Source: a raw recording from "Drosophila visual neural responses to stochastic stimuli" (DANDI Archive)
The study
The authors alter ion channel expression in single cell types of the fly's motion-detection circuit and image direction-selective T4 (light edges) and T5 (dark edges) cells. They ask how input timing sets speed tuning. T4 receives excitation from Mi1 and Tm3, and inhibition from Mi4 and CT1.

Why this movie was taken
It is one of many recordings covering manipulated flies and genetic controls, and was not chosen for what it shows. A living female fly overexpresses the potassium channel slowpoke in Mi1; the imaged T4 and T5 cells carry GCaMP6f (brighter when calcium rises). Two-photon imaging of the optic lobe, 930 nm. Left: fluorescence, fixed contrast. Right: dF/F against each pixel's 25th percentile in the clip, about -36% (black) to +366% (white), dim pixels damped. The clip is the first 59.69 s of a longer recording: 195 frames, each averaging 4 raw frames, about 0.31 s apart if the stated 13 Hz is right (the series header says 3 Hz), so brief events are blurred. The session used visual stimuli, but their type and times here are not stored. Stripes or uniform flicker are probably stray stimulus light. Frames appear already motion-corrected, so black margins and jumps can occur; bleaching is uncorrected. Scale not recorded; the picture may be rotated or mirrored.

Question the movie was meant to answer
Does calcium in T4 and T5 cells change during this minute of the session, and if so where, when and for how long?

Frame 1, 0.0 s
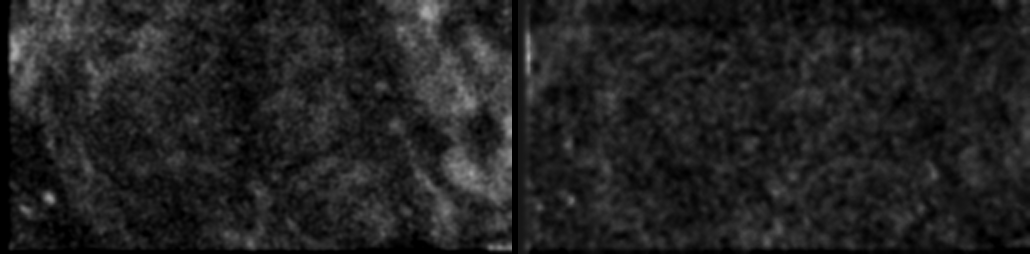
T4 and T5 cells compute the direction of visual motion, T4 for light edges and T5 for dark ones. From other work, T4 dendrites lie in the innermost medulla and T5 dendrites in the first layer of the lobula. Both send axons to the lobula plate, where four layers each receive cells preferring one of four directions. T4 compares Mi1 and Tm3 excitation with Mi4 and CT1 inhibition from neighbouring points in the visual field, so the relative timing of these inputs shapes its speed preference. Slowpoke is a calcium-activated potassium channel; extra copies in Mi1 would probably repolarise it sooner and shorten its drive to T4. T5 gets no direct Mi1 input, so it is a useful comparison. GCaMP6f reports calcium in T4 and T5, not Mi1's voltage.

At this moment the cells look close to resting calcium: dF/F is low and grainy across the tissue, with no band or cluster of terminals clearly active. The bright sliver at one margin is more likely an alignment edge than a response. Baseline fluorescence fills a broad, dim, probably neuropil region, flanked by brighter tissue whose rounded dark gaps could be unlabelled profiles or nuclei. Brightness there may reflect indicator density rather than activity, and I cannot assign layers or separate T4 from T5.

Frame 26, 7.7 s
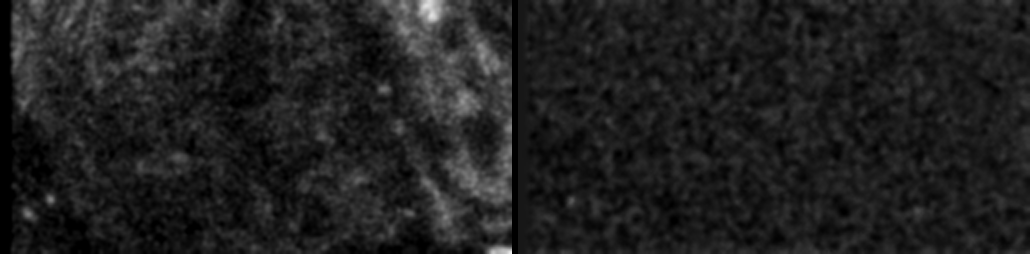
Most T4 and T5 processes stay near resting calcium, but one small spot within the broad dim neuropil may have been briefly active. There, a pair of neighbouring puncta, absent at the start, appears by 1.2 s, is clearest at about 2.5 s with a modest dF/F rise, then fades until only a faint trace remains at 7.7 s. They could be terminals or swellings of one or two cells receiving a short burst of input. GCaMP6f usually decays within about a second, so the slower fade would need continuing input.

The alternative is that the brain moved in depth, carrying these processes through focus: the tissue shifts around 1.2 s, when the edge stripe and a bright spot near the margin also flare. I cannot separate the two. No band of terminals brightens together, as wide-field motion would be expected to produce, so nothing here yet bears on Mi1's altered drive.

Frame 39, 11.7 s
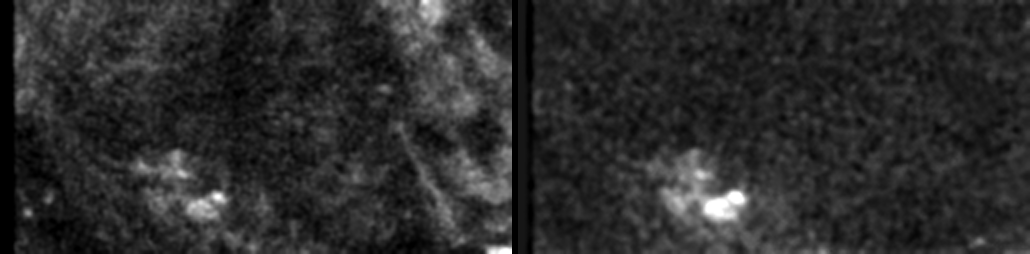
A local group of T4 and/or T5 processes has now fired a strong calcium response, the first convincing one in this clip, and its place is already moving. The pair of puncta noted earlier returns faintly from 9.8 to 11.1 s. The response itself begins at 11.1 s as a patch at one edge of the field. By 11.4 s that patch is at the top of the dF/F scale (about +366% or more), with branches reaching into the neuropil. By 11.7 s it has dropped steeply, and a lobed cluster deeper in, around and beside the puncta, is at the top of the scale instead.

The flanking tissue looks much as it did before, so movement is unlikely to explain so large and local a rise. T4 and T5 terminals map visual space across the lobula plate (PMC5047565), and neighbouring columns view neighbouring points. If this neuropil is the lobula plate, an edge moving across the fly's view would therefore produce this order. T5 needs no Mi1 input, so the response alone says nothing about slowpoke's effect.

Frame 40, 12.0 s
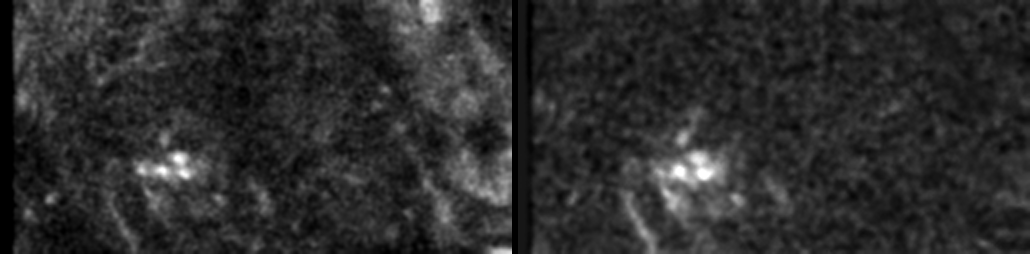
The calcium signal passes on to the next T4 and/or T5 processes along the same line. In one 0.31 s step the two brightest swellings fall from the top of the dF/F scale to roughly +130%. Meanwhile three or four puncta a short distance farther from the edge where the response began, already raised at 11.7 s, reach about the top of the scale. Thin, neurite-like processes appear beside them and could be axons of the cells now responding.

The drop is steep, but the swellings dim where they are and go on fading over the next steps. GCaMP6 indicators can clear at up to about 5 per second (PMC5138832), which would leave about a fifth after one step, so no change of focus is needed to explain it. The flanking tissue keeps its structure apart from small changes in its thin process. Activity passing between neighbouring columns, as an edge crossing the visual field would drive, is therefore the simpler reading, although a slight change in depth cannot be excluded.

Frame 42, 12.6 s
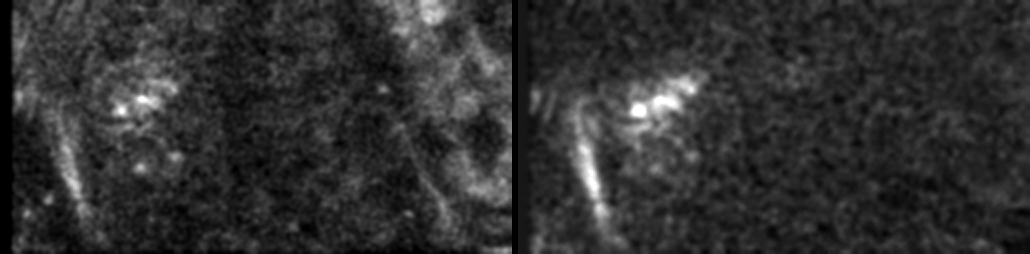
The band of active T4 and/or T5 processes moves on again, with each group brightening as the one behind it fades. The puncta bright at 12.0 s fall to a few faint spots. A smaller cluster next to them is brightest at 12.3 s, and by 12.6 s an oblique row of swellings beyond it reaches the top of the dF/F scale. Since 11.1 s the signal has crossed more than half of the field in one direction, in fairly even steps. Such an advance fits an edge exciting neighbouring columns in turn better than random movement.

Over the same two steps a thick, straight process, perhaps a bundle of neurites, brightens along most of its length beside the patch, on the side away from the flanking tissue. It probably carries calcium in axons of active cells, though no join is visible. The rounded gaps keep their places and the flanking tissue keeps its structure, so neither sideways drift nor a large depth change explains the new row.

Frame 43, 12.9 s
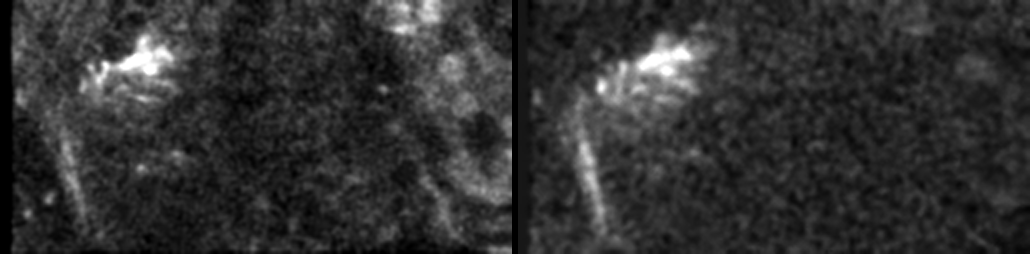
A branched set of T4 and/or T5 processes farther along now carries the signal, probably one or a few arbors whose calcium is high. By 12.9 s the oblique row of swellings has given way to a larger, nearly continuous bright band at the top of the dF/F scale, with fine branches and a separate swelling nearer the thick process. The brightest swelling of 12.6 s falls to about a third where it lay, which is steep but possible for GCaMP6f once its input has passed.

The thick process has passed its peak and dims in place by about a third, as falling calcium would make it do. The rounded gap and the lone punctum keep their places. The flanking tissue changes slightly at this step, so a small depth change may add to the shape of the band. The signal has nevertheless advanced in one direction since 11.1 s, as calcium passing between neighbouring columns would. The rest of the neuropil stays at baseline, so the activity is local.

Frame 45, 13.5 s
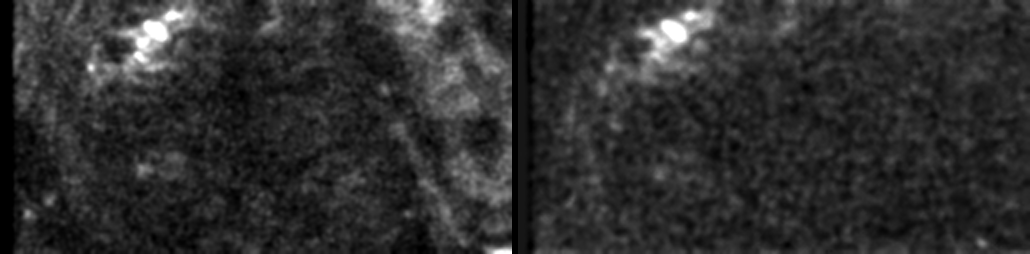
The arbor patch of T4 and/or T5 cells reaches its highest calcium so far at 13.2 s, then begins to lose it. The bright band swells into a large lobed mass with separate swellings at its far side, much of it at the top of the dF/F scale. By 13.5 s it shrinks to one oval swelling and a short chain nearer the field's edge, opposite to the edge where the response began. The active band has thus crossed the whole field in a little over 2 s.

Several parts now change in place. The small swelling nearest the thick process keeps its position while fading, a far-side swelling dims where it was, and a dark notch stays put beside the mass. The thick process also fades in place, to about a fifth of its 12.6 s signal by 13.5 s. Together these support calcium falling in the same processes, with only minor help from any change in focus. The remaining neuropil stays near baseline.

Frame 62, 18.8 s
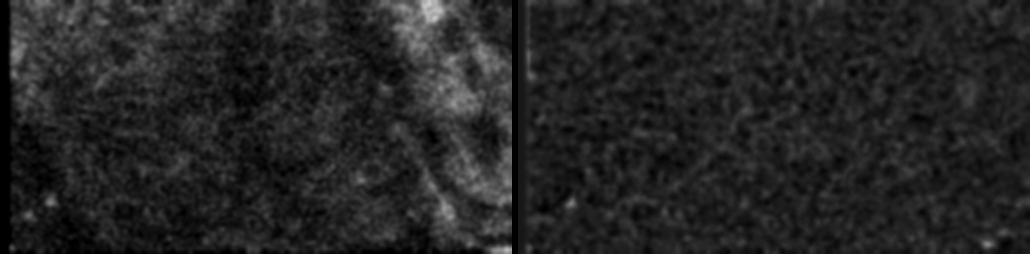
The T4 and/or T5 processes in the active patch return to resting calcium, probably because their input has ended and pumps and exchangers are clearing the calcium. Their largest swelling stays in place as it falls from the top of the dF/F scale at 13.5 s to roughly +160 to +180% at 14.2–14.5 s. A faint trace remains at 15.4 s and is nearly gone by 16.0 s. The swellings behind it lost most of their signal within two steps, so this longer tail suggests some continuing input or a larger calcium load at the end of the path. The rounded gap, the thin flanking process and the puncta near the margin largely keep their places.

The lone punctum in the neuropil fades more gradually over the same seconds. From 16.9 to 18.8 s no other group responds. The main episode therefore lasted a little over 4 s in the field from its onset at 11.1 s, although most places along its path were active for well under 1 s. Its trigger and any effect of slowpoke in Mi1 remain unknown.

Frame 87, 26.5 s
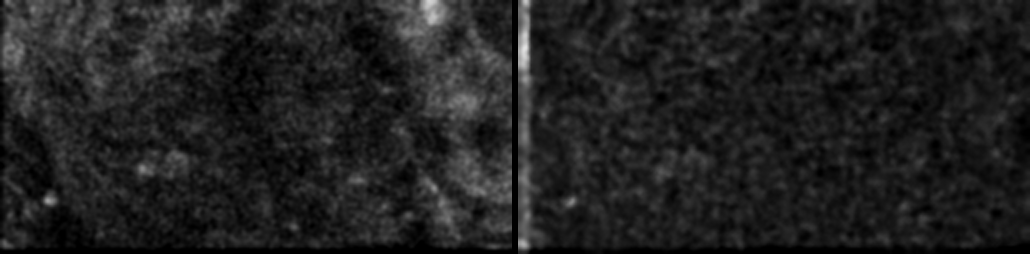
A second band of activity crosses the T4 and/or T5 processes, weaker than the first but taking much the same path in the same direction. A spot in the flanking tissue brightens first, at 20.0 s, and is mostly gone by 21.2 s. At 23.4 s a patch brightens at the field edge where the first episode began. A swelling deeper in follows at 23.7 s, and by 24.0 to 24.3 s another swelling and the thin strands running to it light up together, as axons and their terminals might. The signal moves on through separate swellings at 24.6 and 24.9 s and ends at 25.5 s as one bright spot at the opposite edge.

The crossing takes about 2 s, as in the first episode, which fits another edge moving the same way past the eye. The lower signal could mean that other cells, perhaps the other of T4 and T5, prefer this edge. Alignment shifts at 25.2 s, but the flanking tissue keeps its structure throughout. By 26.5 s the path is near baseline, with faint puncta left. Slowpoke's effect remains untested.

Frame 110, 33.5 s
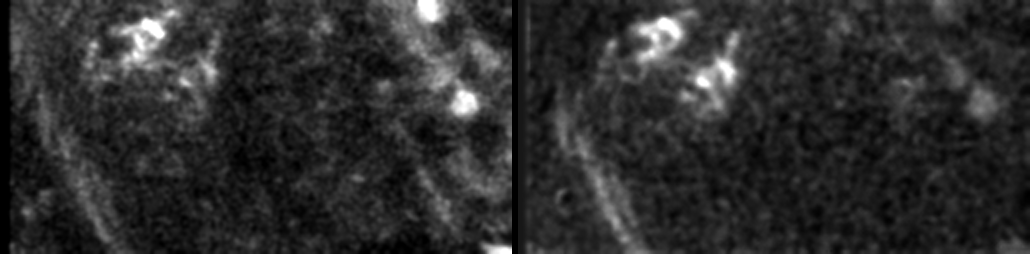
Branched sets of T4 and/or T5 processes raise their calcium strongly after about six quiet seconds, this time starting from the opposite edge of the field. From 27.7 to 31.1 s the tissue stays near rest, and only a faint thin process shows at 32.3 s. At 32.9 s a small group lights up at the edge where the two earlier episodes ended. By 33.2 s it has grown to the top of the dF/F scale, and by 33.5 s a second arbor deeper in the neuropil has joined it. The advance therefore runs the reverse way, as an edge moving in the opposite direction would drive it.

A long process beside them, perhaps an axon bundle, brightens along its length. Rounded spots in the flanking tissue also rise, more modestly. They are probably cell bodies, because their size and outline stay fixed as they brighten. Away from those spots the flanking tissue keeps its structure, so calcium explains this onset better than a depth shift. Most of the neuropil remains at baseline.

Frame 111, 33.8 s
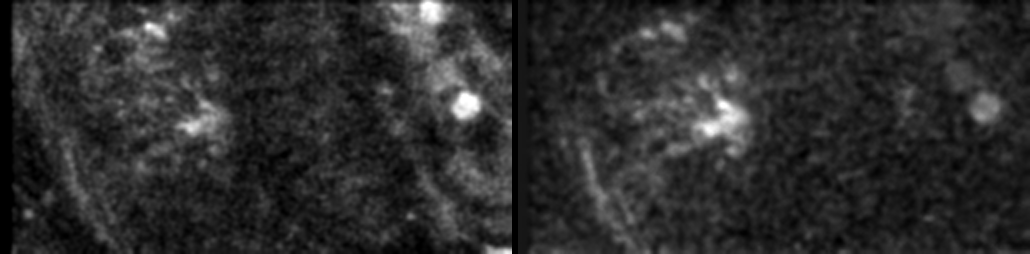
The calcium signal in the T4 and/or T5 processes keeps moving away from the edge where this episode began. Within one 0.31 s step the first arbor drops from the top of the dF/F scale to two modest fragments in its old position, at a little under half of the displayed peak. That is a plausible loss for GCaMP6f after its input has passed. The second arbor's two bright swellings are succeeded by a joined, branched mass at about the top of the scale, farther from the first arbor, with scattered puncta between and beside them. The long process loses one end and resolves into two thin strands, which supports its being a bundle.

The rounded spot in the flanking tissue is now at its brightest and barely moves, as a cell body filling with calcium would look. The tissue around it is unchanged, so neither sideways drift nor a large depth change explains the new mass. Activity passing to neighbouring columns, now in the reverse direction to the first two episodes, is the simplest reading.

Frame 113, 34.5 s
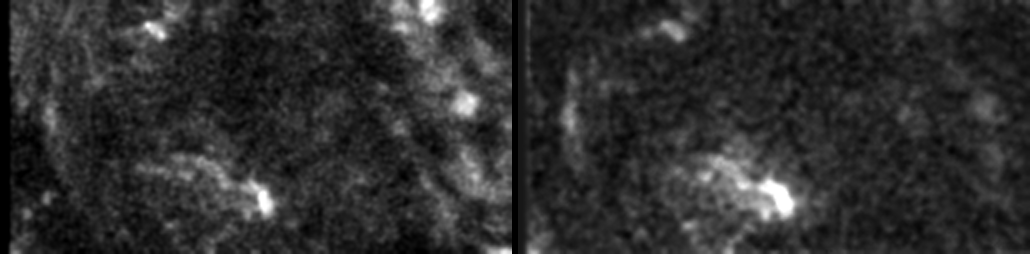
The strong signal in T4 and/or T5 processes keeps advancing away from the first arbor, as calcium rising in neighbouring columns in turn would, driven by a moving edge. By 34.2 s the branched mass is replaced by a lobed, ring-like cluster at the top of the dF/F scale, with a thin process running onward from it. By 34.5 s the brightest swelling lies about where that process led, and a dimmer band trails back across the ring's far side. The dimmer band lies behind the front, where calcium should be clearing.

The first arbor's compact remnant holds a steady, modest signal in its old position, which fits sustained calcium in a few processes. The flanking rounded spot also stays in place and fades more slowly than the neuropil swellings, as a cell body would. The long process gives way to a shorter, differently angled one, which could be a different strand of the bundle carrying activity from the newly active columns. The surrounding tissue keeps its structure, so a depth change is not needed. Slowpoke's effect remains untested.

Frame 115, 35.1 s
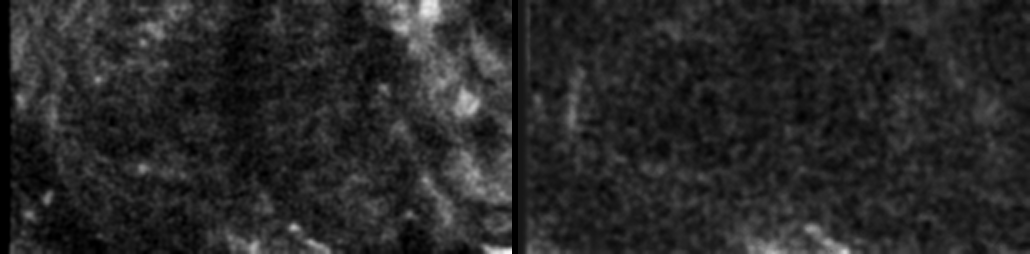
The second group of T4 and/or T5 processes loses its strong signal within about 0.6 s as the active band runs on towards the field's edge. By 34.8 s the brightest swelling has shrunk in nearly the same place, the branches behind it fade, and a thin, beaded process lights up beyond it, running out of the field. The beads could be varicosities on a neurite joined to this arbor. By 35.1 s the swelling is near baseline. Most other swellings on the path lost their signal as quickly, so calcium clearance can account for this.

The beaded process dims while keeping its place, and the long process on the neuropil's far side also fades roughly in place. A diffuse patch brightening at the field's edge continues the advance. It lies where the first two episodes began, so this band has covered nearly their whole path in reverse, in about 2.2 s. The first arbor's remnant falls to about +60% by 35.1 s, so its sustained calcium is ending too.

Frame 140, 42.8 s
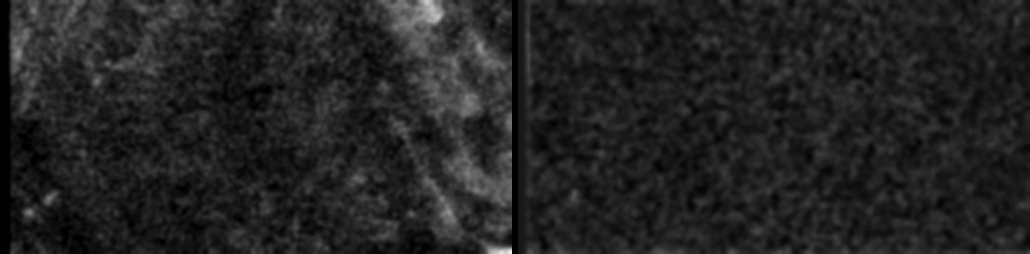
The T4 and T5 processes return to resting calcium and stay there, probably because whatever drove the reversed episode has ended. The diffuse patch at the field's edge and the beaded process are almost gone by 35.4 s, so the band has left the field. That episode therefore lasted roughly 2.5 s.

On the neuropil's far side, a weak, diffuse signal near the long process at 37.5 s is the last trace, and it has gone by 38.8 s. The rounded spot in the flanking tissue dims more slowly while holding its place: it takes about 1 s to lose half of its peak, where the swellings in the neuropil take about 0.3 s. Slower clearance is expected of a cell body, which has more volume for each area of membrane than a fine process. The thin flanking process stays visible to 42.8 s and the tissue's structure is steady, so the quiet is not a loss of focus. Input could be absent or too weak to detect, and this silence says nothing about slowpoke in Mi1.

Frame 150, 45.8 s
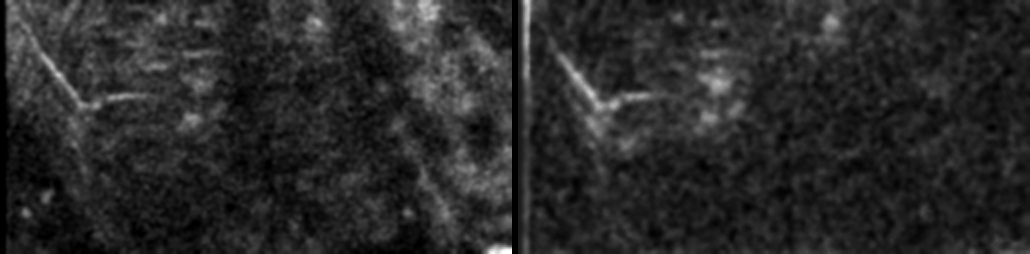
Several T4 and/or T5 processes raise their calcium again after staying at rest until 44.3 s, and the activity once more starts at the edge where the 32.9 s episode began. Two neighbouring groups there brighten faintly at 44.9 s, and by 45.2 s their separate swellings reach or approach the top of the dF/F scale. The flanking tissue barely changes over that step, so a local calcium rise is well supported.

By 45.8 s those swellings have fallen, and dimmer puncta lie deeper in the neuropil, in the direction the last episode took. From 45.5 s a sharply bent neurite also appears, with one limb pointing towards the puncta by 45.8 s. It could be axons turning towards their terminals, though no join is visible. Activity passing to neighbouring columns would produce this order, and the alignment shift at 45.8 s is small.

Onsets at 11.1, 23.4, 32.9 and 44.9 s are 9.5 to 12.3 s apart, with two crossings one way and then two beginning from the other edge. That points to a repeated set of moving stimuli, perhaps edges of both contrasts in two directions, although none is logged.

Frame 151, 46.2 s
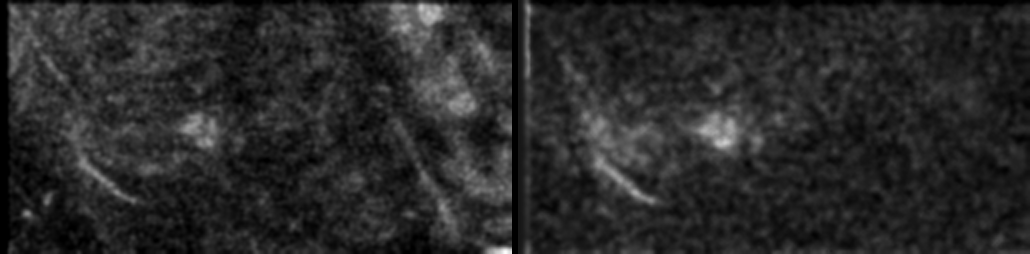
The T4 and/or T5 activity advances another step away from the edge where it began. The upper puncta of 45.8 s fade to a small remnant in nearly the same place. Around and beyond the lower punctum a compact cluster of three or so lobes forms, brighter in dF/F though below the top of the scale. It could be one cell's terminal or a few adjoining ones, with calcium rising there as it clears from the group behind.

The neurites shift in step with it. The bent process loses the limb pointing towards the earlier puncta and its other limb fades, while a separate oblique process lights up farther along, level with the new cluster. Axons of neighbouring columns becoming active in turn would do this, each strand brightening with its own terminals. The bend of 45.8 s may then have been two strands and not one turning axon. The thin flanking process looks sharper, so a slight change in depth may contribute, but it would not explain strands and terminals moving together.

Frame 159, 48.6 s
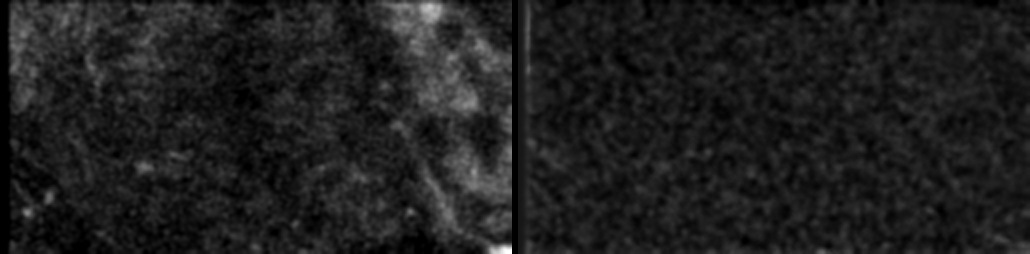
The third strong episode of T4 and/or T5 activity finishes its crossing and ends here, as input stops and calcium is cleared. At 46.5 s the compact cluster loosens into a dimmer, branched trail reaching across the neuropil, and the thin process gains a parallel strand, which suggests neighbouring neurites in a bundle. At 46.8 s the strands are bright along their length, a fine process runs from them across the neuropil, and a hooked process beyond its end lights up farther along the path. This looks like axons leading to active terminals, though no continuous join can be followed.

The original strand then keeps its place while dimming by 47.1 s and is gone by 47.4 s, as falling calcium would make it. One process near the margin brightens at 47.4 s and fades by 47.7 s, perhaps the next strand in the sequence. The flanking tissue looks slightly different from 46.5 to 47.1 s, so a small depth change may add to these shapes.

A pair of puncta, probably the one seen early on, is visible again with little dF/F rise, so its early appearance may have been largely focus. The episode lasted about 2.5 s.

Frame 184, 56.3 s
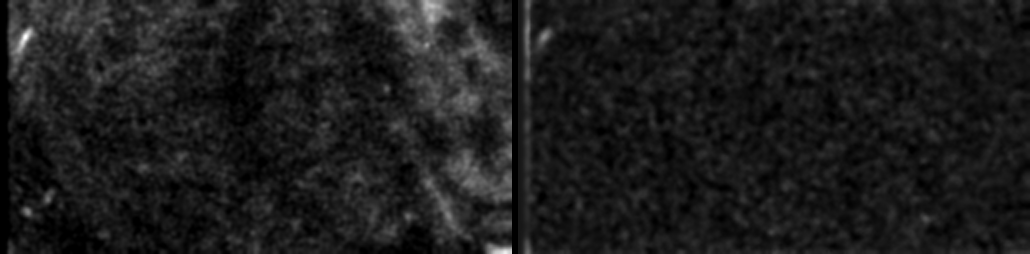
The T4 and T5 cells stay near resting calcium for about 7.5 s after the third strong episode, then one process probably responds alone. Through 55.1 s no group rises above the grain in dF/F, while the rounded gaps in the flanking tissue and the puncta near the margin largely keep their places. The pair of puncta in the neuropil fades from view after about 49.8 s without a matching calcium signal, which again suggests they come and go with focus.

From 55.4 s a short, elongated process, perhaps a neurite, brightens at the field's edge on the neuropil's far side. It reaches roughly +140% by 55.7 s and still holds about +90% at 56.3 s. It could mark calcium entering one cell. The flanking tissue keeps its structure, but the process lies close to the alignment margin, so a small sideways shift could also affect it.

No band of terminals follows it across the neuropil so far. It therefore does not look like the earlier crossings, and should not be counted as the next of them.

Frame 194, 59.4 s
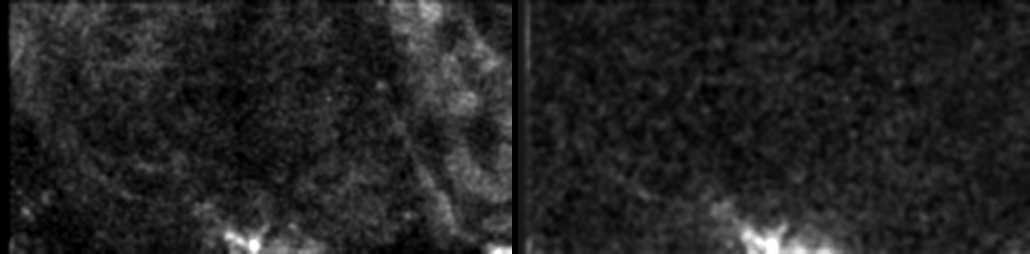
A branched group of T4 and/or T5 processes at the field's edge starts another strong calcium response just as the clip ends. The edge is at rest at 58.8 s and brightens at 59.1 s. By 59.4 s its swellings and short branches reach the top of the dF/F scale, with a diffuse halo beside them. The flanking tissue keeps its structure, which favours calcium.

This is the edge where the first and second episodes began, and the picture at 59.4 s closely matches that at 11.4 s: the same swelling and branches light up, 48 s later. The same cells are therefore very probably being driven again, and brain movement would be unlikely to reproduce such a pattern. The onsets at 11.1, 23.4, 32.9, 44.9 and 59.1 s are unevenly spaced, but they would fit a cycle of four stimuli, about 48 s long, now starting over. The elongated process of 56.3 s holds its place to 57.2 s and is gone by 57.8 s, with no larger response following at once.

Across this minute calcium rises in brief episodes that cross the neuropil while most of it rests. Without stimulus times or controls, none reveals slowpoke's effect.

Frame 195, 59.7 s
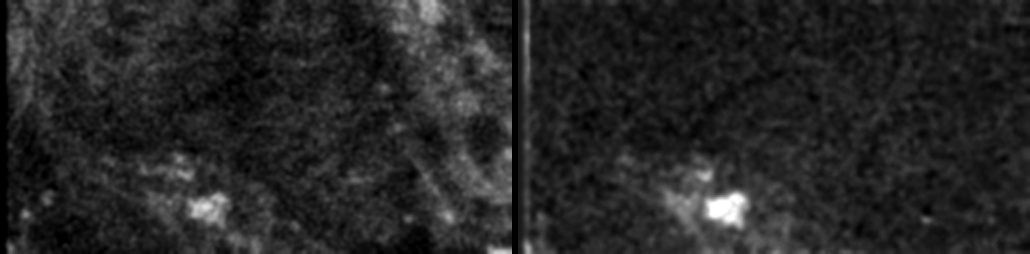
The T4 and/or T5 signal moves from the field's edge deeper into the neuropil, as calcium rises in adjoining processes. The bright branches of 59.4 s fall to a faint remnant within one 0.31 s step, much as they did between 11.4 and 11.7 s. A compact, lobed cluster, perhaps one arbor or a few adjoining terminals, reaches the top of the dF/F scale where only a modest patch lay before, with dimmer branches and a smaller swelling appearing farther on.

This second step also repeats the first episode: the cluster has nearly the same shape and place as the one at 11.7 s, again 48 s later. A tilted arbor sliced at changing depths is unlikely to repeat so exactly, both in order and in timing. The puncta near the margin and the flanking tissue keep their places. Activity passing between columns as an edge crosses the fly's view is therefore the better reading. The clip ends before the rest of the crossing can be seen.

